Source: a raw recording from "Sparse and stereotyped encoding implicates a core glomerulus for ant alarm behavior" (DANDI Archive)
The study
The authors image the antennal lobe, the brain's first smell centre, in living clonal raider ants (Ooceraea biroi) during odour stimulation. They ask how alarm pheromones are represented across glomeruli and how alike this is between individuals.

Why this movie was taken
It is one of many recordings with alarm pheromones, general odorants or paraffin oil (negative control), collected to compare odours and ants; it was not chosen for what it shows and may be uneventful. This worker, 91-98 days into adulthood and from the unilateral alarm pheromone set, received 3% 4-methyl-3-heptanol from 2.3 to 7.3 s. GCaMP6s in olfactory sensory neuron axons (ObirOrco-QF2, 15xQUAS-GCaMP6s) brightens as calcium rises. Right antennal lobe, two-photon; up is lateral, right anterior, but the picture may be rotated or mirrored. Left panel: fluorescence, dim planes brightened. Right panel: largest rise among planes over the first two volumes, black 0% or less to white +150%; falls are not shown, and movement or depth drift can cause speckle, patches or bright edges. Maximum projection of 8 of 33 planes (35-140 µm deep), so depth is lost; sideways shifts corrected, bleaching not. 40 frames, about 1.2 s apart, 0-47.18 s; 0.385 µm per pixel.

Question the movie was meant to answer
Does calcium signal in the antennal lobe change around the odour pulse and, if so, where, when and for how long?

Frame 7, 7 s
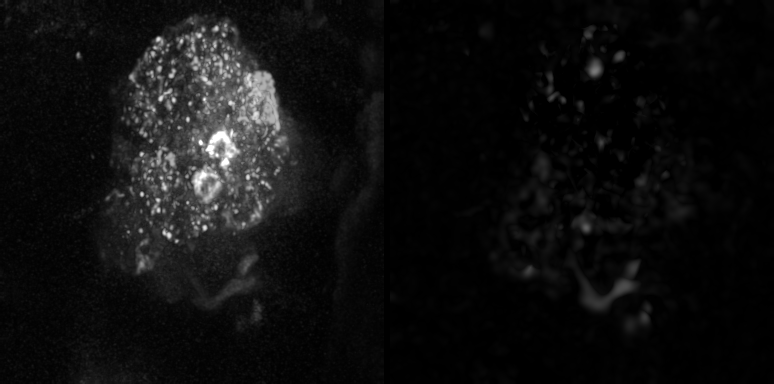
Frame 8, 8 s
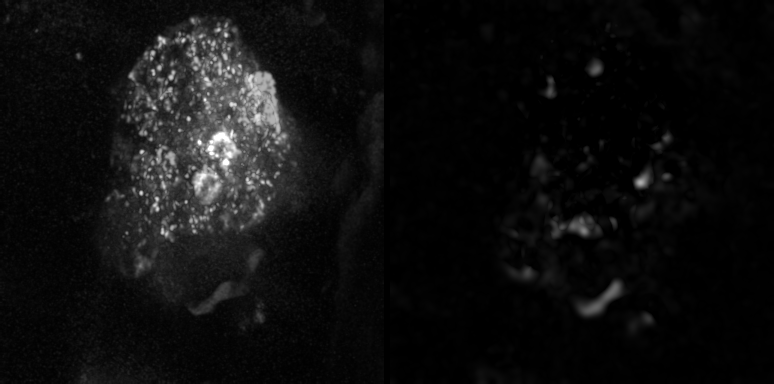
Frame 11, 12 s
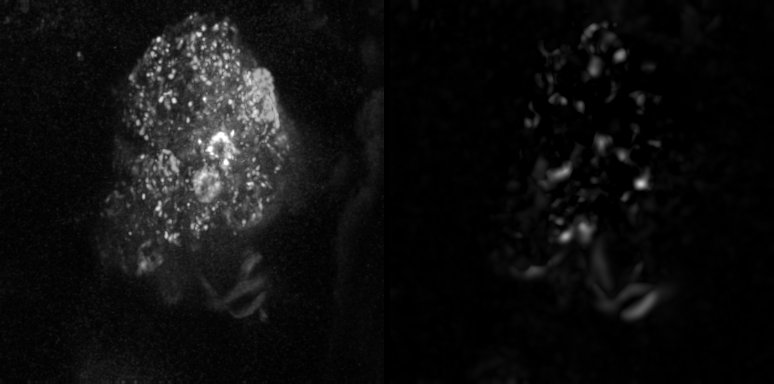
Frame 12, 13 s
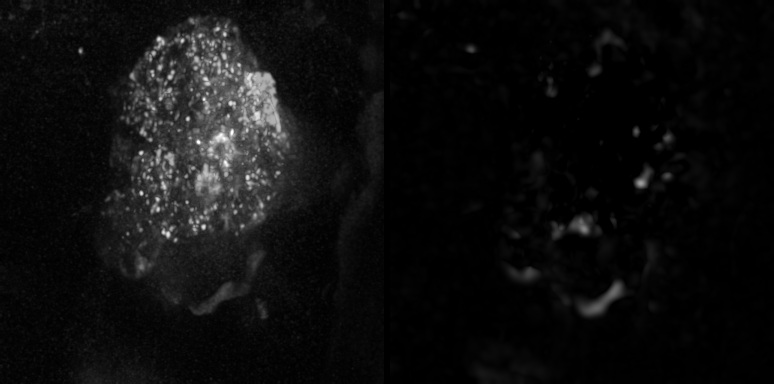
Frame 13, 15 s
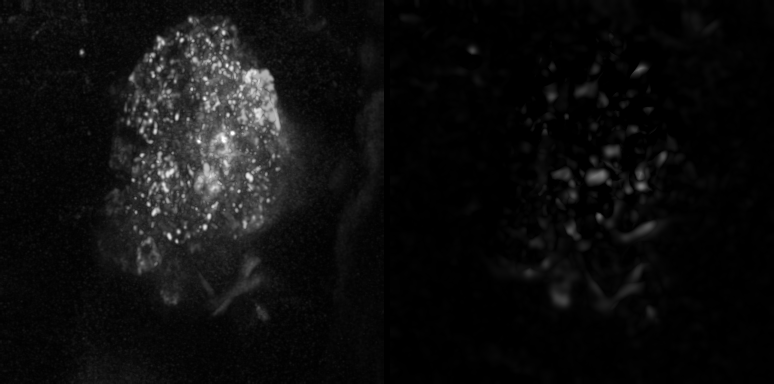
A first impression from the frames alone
Late, slowly fading calcium rise in a spot smaller than a glomerulus. Seen: a patch about 4 µm across is faint at 7 s, sharp at 8 s, peaks above 80% over baseline near 11 s, is about 60% at 17 s and a little over 40% at 21 s, and nears baseline by 35 s. It stays in place through many tissue shifts, with dips at 15 s and 22 s during shifts. Established: axons carrying one receptor usually converge on a whole glomerulus, so input would be expected to fill it. Inference: these terminals probably respond to 4-methyl-3-heptanol late and for more than 20 s past the pulse. The spot may be the edge of a glomerulus between displayed planes, or a few terminals with unusually strong calcium entry. A response confined to part of a glomerulus would be unexpected.

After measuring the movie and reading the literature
Small, lasting pheromone response in an ant's brain
In one living ant, a spot about 4 µm wide in the first smell centre brightened around an alarm-pheromone pulse and faded over tens of seconds, in both of two trials examined; the most likely cause is an ordinary response of one small or partly seen smell unit (glomerulus), though no odour-free control trial was available.

What cannot be tested comes first: no paraffin oil trial was offered, 25 of 33 planes were not available, and there is no calcium-independent marker. Within those limits, a small spot on the lobe's flank responded in 2 of 2 trials of 4-methyl-3-heptanol, in one ant.

The displayed signal rises from under 10% to 85% at 8.5 s and 114% at 10.9 s, and falls to 10% or less from 35 s, while its surroundings stay at 10% or less. The left panel brightens 1.36-fold there, more than any of 188 nearby sites. With one criterion over the whole lobe it is the only sustained peak in this trial; the repeat has two, one of them here, a match expected by chance about 0.7% of the time. The two traces correlate at 0.88, against a median of 0.05 across the lobe. With 4-methyl-3-hexanol the spot is weak, about 15%, although 10 other sites respond and local focus matches the repeat well. In other ants, 1 of 2 shows a similar flank patch of unproven identity.

Measurements against a clean reading: movement causes dips; the last fall, near 35 s, is abrupt and accompanies movement; the baseline drifts down. Image state elsewhere predicts 39% of the variance. The left-panel rise is modest, 36% and 19%. Decay constants differ, 14 and 24 s.

'Late' is not supported. Half rise at 8.5 s lies within 6.0-9.7 s for the 10 hexanol sites, although two places in the repeat differ, at 4.8 and 10.9 s. The laboratory's follow-up describes a 3 s valve delay and peak frames 9-14. The slow fade is real but not special: the signal last exceeds half of peak at 20.6 s, against 15.7-27.8 s at hexanol sites; in the repeat it lasts longer, to 31.5 s. Prolonged signals in sensory terminals are known in flies.

The small size may be made by the display. Planes are 15 µm apart, so the cap of a glomerulus could look like a spot; smoothing, the baseline dilation and damping of dim pixels can trim its edges. The width grows from 3.8 to 6.8 µm at a lower threshold. Maximum projection could not by itself produce the repeated time course.

The source paper could not be opened. The nearest opened paper, PMC11265976, reports sparse glomerular responses to this compound and to its relatives. What remains new is the apparent size alone. An ordinary small or partly seen glomerulus is most likely (inference, about 83%).

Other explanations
1) Depth movement or drift. For: signal dips with movement, an abrupt final fall, drifting baseline, and 39% of the variance predicted by image state elsewhere. Against: same place and timing in 2 of 2 trials, about 0.7% chance of that match, 0 of 188 nearby sites as strong, correlation with baseline similarity 0.16, weak in a well-matched hexanol trial. An odour-triggered movement repeated at one place is not fully excluded. About 5%.
2) A response truly confined to a few terminals in a larger glomerulus. For: half-width 3.8-4.1 µm in both trials; large hexanol regions are about 6.6-10 µm (areas; the largest are clipped, which enlarges them). Against: 15 µm plane spacing, no visible outline, and width 6.5-6.8 µm at 15% of peak. About 8%.
3) Air flow or vehicle. Against: weak with hexanol. Paraffin oil untested. About 3%.
4) Spontaneous activity. Against: same onset in two trials. About 1%.

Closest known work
Nearest opened: PMC11265976. Same species, indicator, rig and compounds; few glomeruli respond to 4-methyl-3-heptanol, with responses summed over frames 6-40. Differs: whole glomeruli, 48% odour in the plotted data. Left as new: only the small apparent width of this response, which the planes shown cannot test.
PMC5960692 (opened, passages): 'prolonged' calcium responses in fly sensory axons outlast the odour; different species and scale.
PMC3226658 (opened, passages): in flies a 5 s odour adds a delayed second calcium component, and responses last about 40-90 s; different species and a bioluminescent reporter.
PMC2841603 (search only): carpenter ant lobe calcium imaging.
PMC13733831 (opened, but only 2,027 characters and no match): spontaneous activity in developing ants.

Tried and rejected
Movement as the whole cause: rejected by repeat, hexanol trial, nearby sites and lobe-wide match. Image-state regression was not decisive: R2 0.39 for the spot, 0.43 for patch (229,193), 0.60 for the strand below the lobe. Frame-by-frame local registration gave shifts of at most 0.4 px but may be biased low by fixed texture and cannot see depth. 'Late' onset rejected. In the repeat trial two other places had different half-rise times, 4.8 s at (95,227), which did not pass the sustained-rise test, and 10.9 s at (180,209), so timing is not uniform across the lobe. The (186,282) patch in rec_15992628 has half rise at 8.5 s, but is matched by position only. A guessed id, PMC9882311, was unrelated.

